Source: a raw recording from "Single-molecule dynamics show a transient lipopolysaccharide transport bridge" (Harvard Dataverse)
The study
The authors image single dye-labelled subunits (LptA, B, C, D or E) of the machine that carries lipopolysaccharide (LPS) from the inner to the outer membrane of bacteria (inferred to be live Escherichia coli), under several inductions or inhibition, with controls.

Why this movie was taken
One of several recordings of labelled LptB, the cytoplasmic ATPase of the inner-membrane complex, in cells carrying arabinose-inducible extra wild-type LptC. Here arabinose was added (concentration unknown); uninduced controls were also filmed. Grey is LptB (tag and dye unknown); cell outlines are not shown. TIRF lights only the cell side next to the coverslip. 150 frames, 0.10 s apart, 0 to 15.2 s, from a 51 s recording; no stimulus during it. Spot-rich 30.7 µm crop, enlarged 2x to 0.080 µm per pixel, lightly smoothed, static background subtracted, fixed contrast; the brightest objects saturate. No bleach or drift correction. Spots are diffraction-limited and may vanish by bleaching, blinking or leaving the lit zone; some may be dye on glass. Brightness and counts are not comparable between movies.

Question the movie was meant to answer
How do single LptB molecules behave when extra LptC is induced, compared with uninduced cells?

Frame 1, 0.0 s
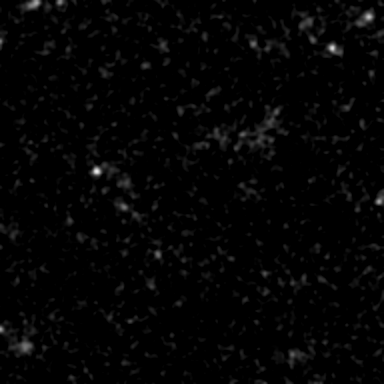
Each Lpt machine is powered by a pair of LptB ATPases sitting under LptF and LptG on the cytoplasmic face of the inner membrane. ATP hydrolysis pulls LPS out of that membrane and pushes it through LptC onto a periplasmic bridge of LptA, which docks on LptD/E in the outer membrane. LptB never touches the bridge, so its movement reports indirectly on its complex. In a bridged complex it should be tethered to the slow outer membrane and nearly still. In an unbridged LptB2FG or LptB2FGC it should wander in the inner membrane, and free in the cytoplasm it should move too fast to form a spot in a 0.1 s frame. Extra LptC could help complexes join bridges, or it could occupy LptA without LptB2FG and leave fewer joined; the recording probes which behaviour LptB shows.

At the start, a few LptB signals are compact and bright, so those molecules probably moved little during the exposure, though dye on glass would look the same. Fainter, spread patches, including an elongated one several micrometres long, may be LptB moving within one or more cells, or out-of-focus dye and cell background. Without outlines, and from one frame, tethered and mobile LptB cannot yet be separated.

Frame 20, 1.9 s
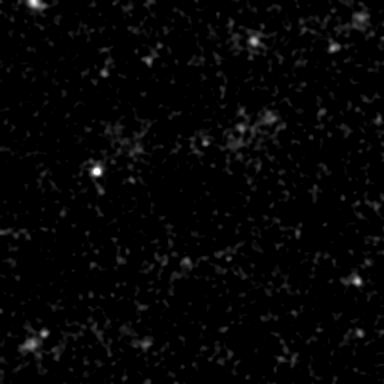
Some LptB now appears held in place while other LptB keeps rearranging, so two behaviours begin to separate. The brightest molecule, and the one near the upper right, show no clear displacement over nearly 2 s. In an unbridged complex free to wander, LptB should have shifted visibly by now, so this favours tethering through an LptA bridge. Dye on glass would stay just as still, and the brightest object's steadiness and strength, probably more than one dye, keep that option open.

In the elongated patch, spread signal sharpens into a few spots in a row around 1 s, then blurs again. Spots return near the same sites, which suggests LptB slowing or pausing between mobile spells, though blinking of confined molecules would look similar. At about 7 µm, the patch may span more than one cell.

One molecule at the field edge is lost after about 1 s, and another appears late toward the lower right; bleaching, blinking or movement through the lit zone could explain these.

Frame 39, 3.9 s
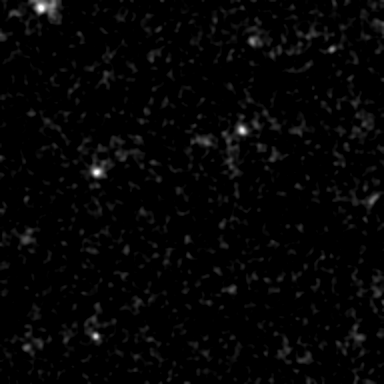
LptB in the elongated patch keeps switching between spread and compact signal, now ending as one sharp spot. Through the interval its brightest part stays within roughly 0.8 µm, blurring most at 3.3–3.6 s before sharpening at 3.9 s close to where a spot lay at 1.9 s. Confined LptB that slows, perhaps as its complex engages a bridge, would explain this; so would a different dye blinking on there, and frames this far apart cannot prove identity.

A clearer newcomer is LptB toward the lower left: absent at 1.9 s, visible by 2.2 s, and held within about 0.2 µm until 3.5 s. It dims, and from 3.7 s compact signal lies about 0.7 µm away. LptB may have come loose and been held again nearby, or a second molecule switched on as the first went dark. The paired signals beside it weaken after 2.9 s, and the lower-right spot is lost by 2.6 s, so many sightings are brief.

LptB between the patch and the top edge, present since the start, stays within about 0.3 µm throughout this interval. The brightest object also remains fixed for nearly 4 s, which still cannot distinguish bridged LptB from dye on glass.

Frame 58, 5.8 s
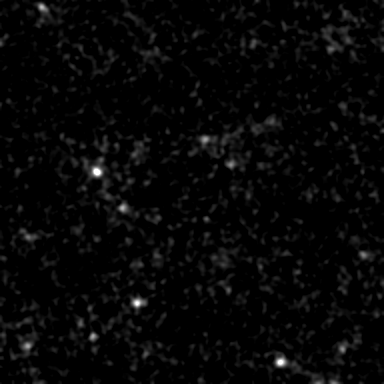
More LptB now shows confined spells of a second or more, so holding in place is not limited to the brightest object. In the elongated patch, the molecule that sharpened at 3.9 s stays within about 0.3 µm until 4.9 s, then is lost by 5.2 s, leaving faint spread signal. Release from an LptA bridge into mobile diffusion would fit, but so would bleaching or blinking. A second LptB, about 3 µm away, keeps its position from 4.2 to 5.8 s, so the loss is local.

The lower-left LptB flickers but stays within about 0.3 µm of the place it took up at 3.7 s, a hold of about 2 s there. Another below the field's centre, clear by 4.9 s, also holds through 5.8 s. The upper-right molecule dims for a single frame at 5.8 s but has otherwise kept its site since the start. Others last about a second: a pair toward the upper left is gone by 5.8 s. A bright newcomer at lower right, seen only at 5.8 s, cannot yet be classified.

Confined LptB therefore occurs with LptC induced; whether it is more or less common needs the uninduced cells.

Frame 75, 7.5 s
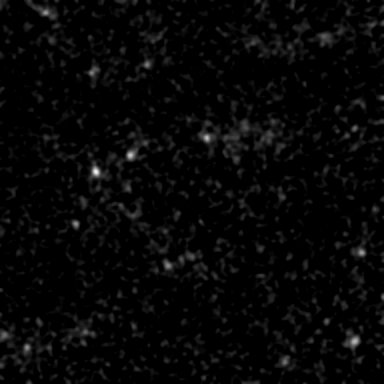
LptB shows its clearest contrast yet between held and moving molecules. Near the field's centre, spread signal at 6.1 s sharpens at 6.4 s, blurs again, then forms a compact signal whose peak advances steadily until 7.5 s, about 1 µm from the 6.4 s site. If this is one molecule, it is probably LptB in an unbridged complex wandering in the inner membrane; successive dyes could mimic the path.

At one end of the elongated patch, LptB stays put from 5.8 to 7.5 s, while the signal beside it remains spread and changing. The upper-right LptB holds its site to 7.2 s, within about 0.2 µm since the recording began, then is lost in a single 0.1 s step. By 7.5 s diffuse signal lies about 1 µm away. The abrupt end is what one bleaching dye would give, though fast release would look the same. LptB below the field's centre fades by 7.2 s after about 2.5 s, as bleaching would produce.

The brightest object drops sharply by 6.9 s and partly recovers without moving, suggesting a few blinking dyes rather than a large aggregate, though not excluding dye on glass. Two other LptB, each about 3 µm from it, also hold in this interval: one from before 5.8 to 7.0 s, the other from about 6.1 s to 7.5 s.

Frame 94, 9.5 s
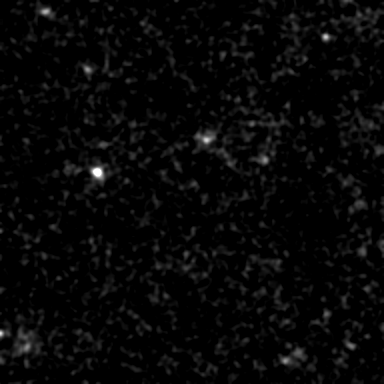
LptB mostly repeats the mix of confinement and brief visits, with confinement now lasting longer at some sites. At the end of the elongated patch, LptB has kept within about 0.2 µm since 4.2 s, more than 5 s in all. That is as expected for a bridged complex, although inner-membrane proteins can also be confined for other reasons: TonB without ligand stays within about 0.27 µm [PMC5147803]. Beside it, LptB signal about 3 µm away is compact from about 8.0 to 8.9 s, then fades, so dwells differ within the patch.

At upper right, the diffuse signal of 7.5 s resolves into a compact spot at that same place by 7.9 s, weakens, and is sharp there again at 9.5 s. LptB may have moved about 1 µm and been held again, although a second dye switching on would look identical.

The LptB about 3 µm from the brightest object is lost by 7.9 s. Below that object, LptB reappears at 7.9 s on the site it held until 7.0 s and flickers there to 8.7 s, so this is probably a held molecule with a blinking dye. A neighbour about 1 µm away is compact for only four frames, 8.2 to 8.5 s, as a mobile or bleaching molecule would be. The brightest object regains intensity without moving, still not excluding dye on glass.

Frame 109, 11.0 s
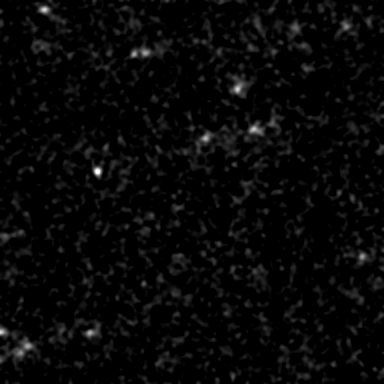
LptB keeps reusing a few sites, while most new sightings last half a second or less. In the patch just above the field's centre, LptB signal blurs at 9.8 and 10.5 s but re-forms each time at nearly the same site. About 4 µm away, a second LptB stays within roughly 0.5 µm from 9.8 to 11.0 s. Bridged complexes whose dyes flicker, with other mobile LptB passing around them, would probably look like this; repeated release and recapture is also possible. LptB near the upper-left corner also holds for the whole interval, and one at lower right and one at the right edge each last about a second.

Toward the top, LptB signal appears at one site at 10.5 s and at another about 1 µm away by 10.6 s. Both are present at once and their brightness alternates, so two flickering molecules explain them better than one that moves. A sharp LptB appears above the patch within a single 0.1 s step at 10.7 s, as a dye switching on would, and spreads by 11.0 s without leaving.

The upper-right LptB is lost by 9.8 s after about 2 s at its second site. The brightest object dims without moving, so its nature remains open.

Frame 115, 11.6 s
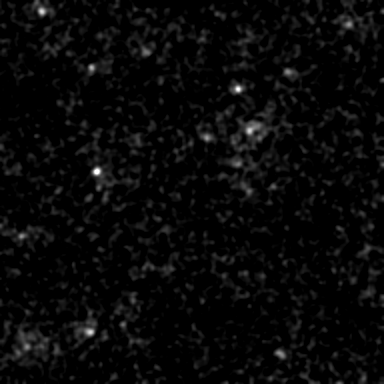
Consecutive 0.1 s frames now show that flicker and movement are separate things for LptB. The newcomer above the central patch is sharp at 11.1 s, nearly lost by 11.3 s and sharp again from 11.4 to 11.6 s, within about 0.1 µm of where it was. A molecule roaming the membrane would be unlikely to return so exactly, so this is probably held LptB with a blinking dye; dye on glass could do the same. A neighbour in the patch is clearest at 11.3 s, so a general loss of focus or light does not explain the dimming.

That neighbour holds its site throughout, whereas LptB signal 3–4 µm away spreads at 11.1–11.3 s and condenses about 0.4 µm from its earlier peak, consistent with mobile LptB there.

Of the two lobes toward the top, one fades after 11.2 s while the other dims briefly and is still at its site at 11.6 s, as two separate molecules would behave. The lower-left LptB stays in place; the right-edge one is gone by 11.1 s.

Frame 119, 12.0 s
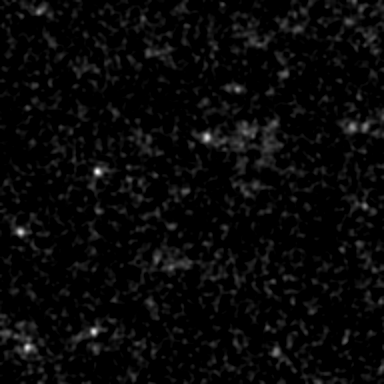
LptB condenses into compact signals at several sites while flickering at others. Right of the central patch, spread signal at 11.7 s resolves into a spot that keeps its place from 11.8 to 12.0 s, joined by a second about 1 µm away. The lower-left corner signal also sharpens by 12.0 s. LptB slowing, perhaps on engaging an LptA bridge, would fit, but a few frames cannot exclude a dye switching on.

The blinking molecule above the central patch is nearly lost at 11.7 s and only partly recovers, at the same site, by 12.0 s, supporting held LptB with an unstable dye. Below it, one LptB holds within about 0.1 µm throughout while its neighbour, 3–4 µm away, spreads, condenses and spreads again, as mobile LptB would.

The lower-left LptB creeps steadily by about 0.3 µm, so "in place" was too strong: it may be loosely confined, or two nearby dyes may be blending. The brightest object stays fixed.

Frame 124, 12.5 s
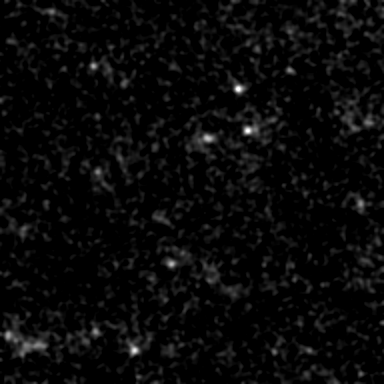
LptB keeps compact signals at several sites while its fluorescence fades or flickers at others, and the brightest object suddenly loses more than half of its light. It is steady through 12.3 s, weaker at 12.4 s and dim at 12.5 s, with its peak still at the same site. Several dyes going dark or bleaching within 0.2 s would explain this; departure of the whole object would not, because a signal remains in place.

In the central patch, the molecule at one end keeps its site. The signal about 3 µm away is compact at 12.2 s, spread at 12.3 s, and a sharp spot at 12.4 s that lies within about 0.2 µm at 12.5 s. LptB slowing, perhaps on joining an LptA bridge, would look like this, but so would a dye switching on.

Below the field's centre, another LptB sharpens by 12.2 s and then barely moves. The blinker above the patch disappears twice and returns brightly at its old site, strengthening the case for a held molecule with an unstable dye.

The lower-left LptB stops creeping and stays within about 0.25 µm, so loose confinement fits better than directed drift. A newcomer about 3.5 µm away coexists with it, so it did not simply jump there. The left-edge LptB fades in place, probably by bleaching.

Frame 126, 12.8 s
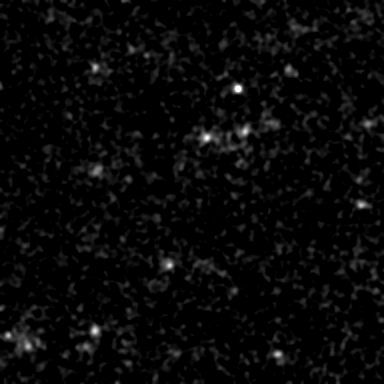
LptB mostly stays held over these three frames, and one molecule's signal is lost abruptly. The newcomer about 3.5 µm from the lower-left LptB, sharp at 12.5 s, is gone at 12.6 s and does not return, while that neighbour brightens at its own site. A local one-frame loss fits a single dye bleaching or entering a dark state; LptB moving away too fast to form a spot would look the same. Toward the lower right, LptB that had weakened at 12.5 s regains its site at 12.6 s and sharpens there.

The brightest object stays dim, and at 12.8 s its signal is broader but not displaced, so some of its dyes are still dark or lost.

In the central patch, one LptB stays within about 0.1 µm. The other, about 3 µm away, which I suggested was slowing, dims, elongates and shifts about 0.2 µm by 12.8 s, so any tether there may be loose or brief. In the lower-left corner, spread signal condenses into a spot that holds for two frames.

The blinker above the patch remains bright and fixed. Several other molecules also keep their sites, including those below the field's centre and at the right edge.

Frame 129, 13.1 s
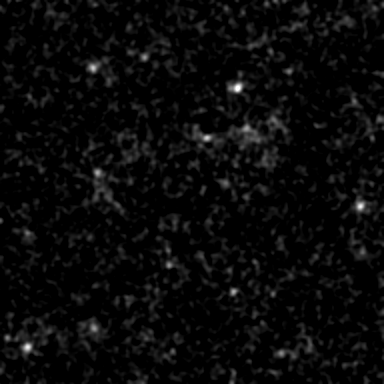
LptB signal at the brightest object is unsteady while many neighbours stay held. Its dimmed core, compact at 12.9 s, nearly sinks at 13.0 s into spread signal about 2 µm across. By 13.1 s a compact core is back at the old site, with a faint tail extending from it. The haze around the site nearly doubles in that one frame, so mobile LptB passing beside a flickering, held object fits better than its release and recapture.

In the central patch, one LptB dims without moving. The other, which I thought loosely tethered, stays within about 0.2 µm until 13.0 s and then spreads, so its hold still looks brief.

Below the field's centre, LptB dims, recovers and dims again within about 0.2 µm, as blinking would produce. The lower-left LptB also nearly vanishes, then returns weakly and blurred.

The blinker above the patch holds, but a faint signal appears about 0.6 µm away from 12.9 s. A second LptB there is likelier than movement, because the main spot stays fixed.

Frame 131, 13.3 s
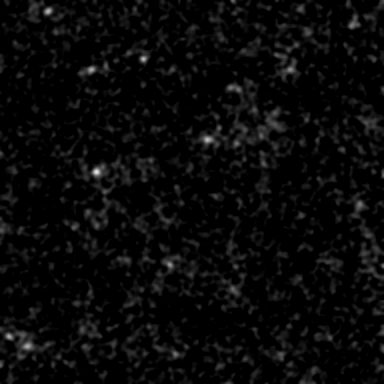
LptB signal at the blinker's site above the central patch drops abruptly: bright and fixed through 13.2 s, then only a weak, two-lobed remnant at 13.3 s. One lobe lies where the faint companion was, about 0.6 µm away, so two neighbouring LptB remain likelier than one moving. This molecule has returned after earlier losses, so a dark state is as plausible as bleaching.

The brightest object stays within about 0.1 µm and regains part of its light by 13.3 s, while the tail seen at 13.1 s is gone one frame later. Its dim spell of about 0.8 s was therefore at least partly dark dyes on something that never left.

The central patch's steady LptB also holds within about 0.2 µm, while signal across the rest of the patch stays spread, as mobile LptB would. At the right edge, LptB dims with little displacement, probably by blinking or bleaching. The lower-left LptB is nearly lost. Near the upper-left corner, compact LptB at 13.3 s lies about 0.5 µm from the molecule held there until 12.0 s, so it may be the same one after a dark spell or a neighbour.

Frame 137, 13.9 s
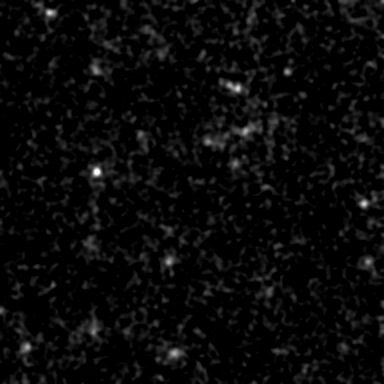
LptB at several sites returns to the position it had before dimming, which points to dark dyes on held molecules more than to departures. Above the central patch, the two-lobed remnant nearly disappears at 13.4 s, re-forms by 13.5 s and is bright again at 13.7–13.8 s. The earlier loss was therefore probably a dark state. Its companion stays about 0.7 µm away while only the main lobe brightens, supporting two neighbouring LptB. The brightest object, after a dip at 13.6–13.7 s, is almost back to its earlier strength by 13.9 s, still at its own site.

In the central patch, the steady LptB dims and blurs after 13.6 s without clearly leaving. About 3 µm away, another LptB condenses at 13.4 s and holds within roughly 0.2 µm through 13.9 s; a bridge capturing a mobile complex would fit, but so would a dye switching on.

The right-edge LptB recovers twice near its old site, favouring blinking over bleaching, and a newcomer almost 5 µm below it persists from 13.7 s. The upper-left-corner LptB also stays put, so it now looks held. Dye on glass remains possible for such fixed spots.

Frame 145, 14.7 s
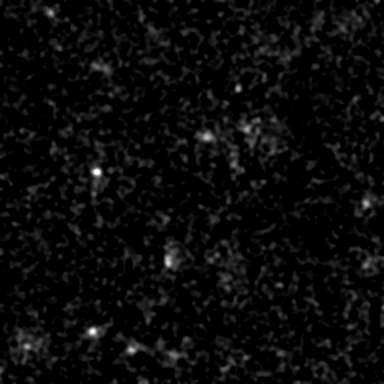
Many held LptB molecules are still where they were, so most of this interval's change is in their dyes rather than their positions. The blinker above the central patch dims at 14.0 s, stays bright from 14.2 to 14.6 s, then weakens within about 0.1 µm of its old site. The lower-left LptB disappears at 14.0 s, returns by 14.2 s and is sharp by 14.7 s, so its earlier near-losses were probably dark states.

In the central patch, the LptB I thought only briefly held keeps condensing within about 0.2 µm, at 14.0 s and again at 14.4–14.6 s, with spread signal around it. A blinking tethered LptB amid mobile ones now fits better than repeated capture, though capture at one site remains possible.

On the upper left, a second LptB appears about 2.7 µm from the first. Both are visible at 14.4 s, so this was not a jump. The small LptB near the upper right shifts about 0.4 µm and is lost by 14.7 s, suggesting a looser hold. The brightest object remains fixed.

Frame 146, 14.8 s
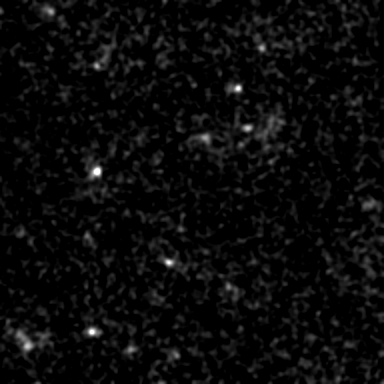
LptB mostly stays held across this single 0.1 s step, while its dyes and the looser signal around them fluctuate. The blinker above the central patch, weak at 14.7 s, is bright again at the same site, so that dimming was another dark state. Its faint companion also reappears about 0.6 µm away, again favouring two neighbouring LptB.

In the central patch, the repeatedly condensing LptB sharpens within about 0.1 µm of its last site. Spread signal persists on its far side, consistent with tethered LptB beside mobile complexes. About 3 µm away, the other LptB dims and gains a tail without its peak shifting, so a passing molecule is as likely as its release.

Below the field's centre, LptB becomes compact as the haze beside it fades. The right-edge LptB blurs, and a newcomer appears toward the top; one frame cannot classify either. The held LptB on the left and at lower left barely move, though dye on glass would look the same.

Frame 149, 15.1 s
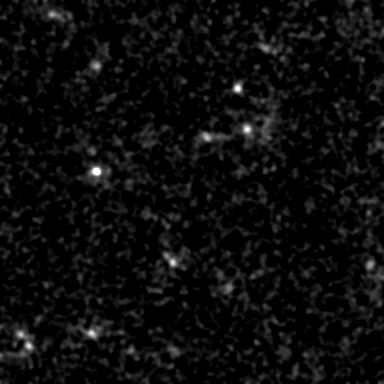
LptB remains split between held molecules and looser signal around them. In the central patch, one LptB sharpens and stays within about 0.2 µm. Its neighbour, about 3 µm away, also keeps its peak in place, while its tail lies on one side, becomes a separate faint signal at 14.9 s, and ends up on the other. A tail that changes sides fits mobile LptB passing a tethered molecule better than that molecule's release.

Below the field's centre, LptB brightens at 14.9 s, dims, and creeps about 0.3 µm, gaining a second lobe by 15.1 s, so it may be loosely confined or have a neighbour. In the lower-left corner, haze resolves into two LptB about 1 µm apart.

The right-edge LptB fades at 14.9 s and is lost by 15.0 s. Almost 5 µm away, the LptB that had appeared at 13.7 s returns to its own site by 15.1 s after a dark spell, so the two are separate molecules, not one that wandered. The blinker dims and recovers in place; its companion is lost, probably to a dark dye.

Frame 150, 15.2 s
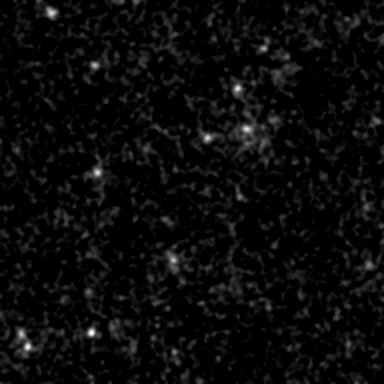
Most LptB molecules stay held over this last 0.1 s step, while the dyes and the looser signal around them change. The brightest object, saturated at 15.1 s, loses about 40% of its light in this one step without moving, another sign of several dyes that switch or bleach together. In the central patch, both held LptB keep their sites within about 0.15 µm. One loses its tail and sharpens, and the other dims amid spread signal, which again fits mobile LptB passing tethered molecules. The two lower-left-corner LptB persist about 1.1 µm apart, so they are probably separate molecules. The lower-left LptB sharpens in place.

Below the field's centre, LptB shifts only about 0.2 µm as its side lobe weakens, so the creep may be loose confinement or blending with a neighbour. The LptB at the right edge weakens nearly in place, as blinking or partial bleaching would produce.

With LptC induced, then, long-held LptB coexists with apparently mobile LptB. Whether the held ones are on LptA bridges or glass, and whether LptC shifts the balance, needs the uninduced cells and outlines.

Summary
LptB is the ATPase pair that drives LPS from the inner membrane along an LptC–LptA bridge to LptD/E. A bridged complex should be nearly still and an unbridged one should wander. Both kinds of signal appear with LptC induced. The brightest object stays within about 0.2 µm from 0.0 to 15.2 s, losing and regaining light without moving. LptB at one end of the central patch keeps its site from about 4.2 to 15.2 s, and the blinker above the patch from 10.7 to 15.2 s, through several dark spells. The upper-right LptB holds for 7.2 s, then is lost in one 0.1 s step. Averaged over time, the looser signal forms faint rod shapes like cells, so much of it is probably LptB moving in the membrane; near the field's centre one signal advances about 1 µm between 6.4 and 7.5 s. Most sightings last half a second or less. Several apparent losses, such as the blinker's at 13.3 s, end with return to the same site, so much of the change is dye behaviour. No overall shift between held and mobile LptB was visible. The general background rises through the movie, which makes the faint late signals less certain.

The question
This movie answers the question partly. It shows that, with extra LptC induced, some LptB is held for seconds while other LptB appears mobile. The frames at 7.5, 12.5 and 15.2 s show it best: the same central-patch site is occupied in all three while the signal beside it changes. Two uninduced recordings show the same two behaviours. Signals linked for a second or more make up about 69–84% of sightings in three induced recordings and 78–82% in the two uninduced ones, so no difference stands out. That is too few films, with too different signal and background, to exclude one. Stillness fits LptA-bridged complexes but does not prove them. An inner-membrane protein does slow when linked to the outer membrane (TolA, PMC5852019), yet TonB is confined to about 0.27 µm even without ligand (PMC5147803). In the outlined films most signals lie on cells, but an induced and an uninduced film each have a very bright fixed object off the cells, so dye on glass is real. The bridged fraction needs tracks and dwell times from many outlined cells per condition.

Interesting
1. LptB recurs at a few sites. The lower-left LptB is present from 3.7 to about 6.2 s, absent for over 4 s, and back from 10.6 s within about 0.3 µm. In the central patch, the second site is compact from 2.3 to 5.0 s, mostly spread until 11.4 s, then often compact again about 0.3 µm away. This could be long dark spells of one dye, successive dyes, or a place where bridges repeatedly form. Recurrence is fairly sure, the cause is not. Two-colour imaging with LptD, plus a dye that blinks less, would test it.

2. Some LptB seems loosely confined. The molecule below the field's centre ranges over about 0.5 µm from 11.8 to 15.2 s; a similar signal lay about 0.3 µm away from 7.0 to 8.2 s, with little between. It might be a short-lived or incomplete bridge, a complex in a membrane domain, or blended neighbours. Confidence is low. Tracking at higher localisation precision, with LptA depleted, would help.

3. The brightest object loses and regains much of its light in place: at about 6.9 s, from 12.5 to 13.2 s, and again at 15.2 s. Several dyes are likely. It sits where faint rod-shaped signals meet, which favours a place on or touching cells, perhaps LptB pairs or clustered complexes, but glass-bound dye remains possible. Confidence is moderate for several dyes, low for clustering. Counting bleaching steps and imaging unlabelled-strain controls would test this.

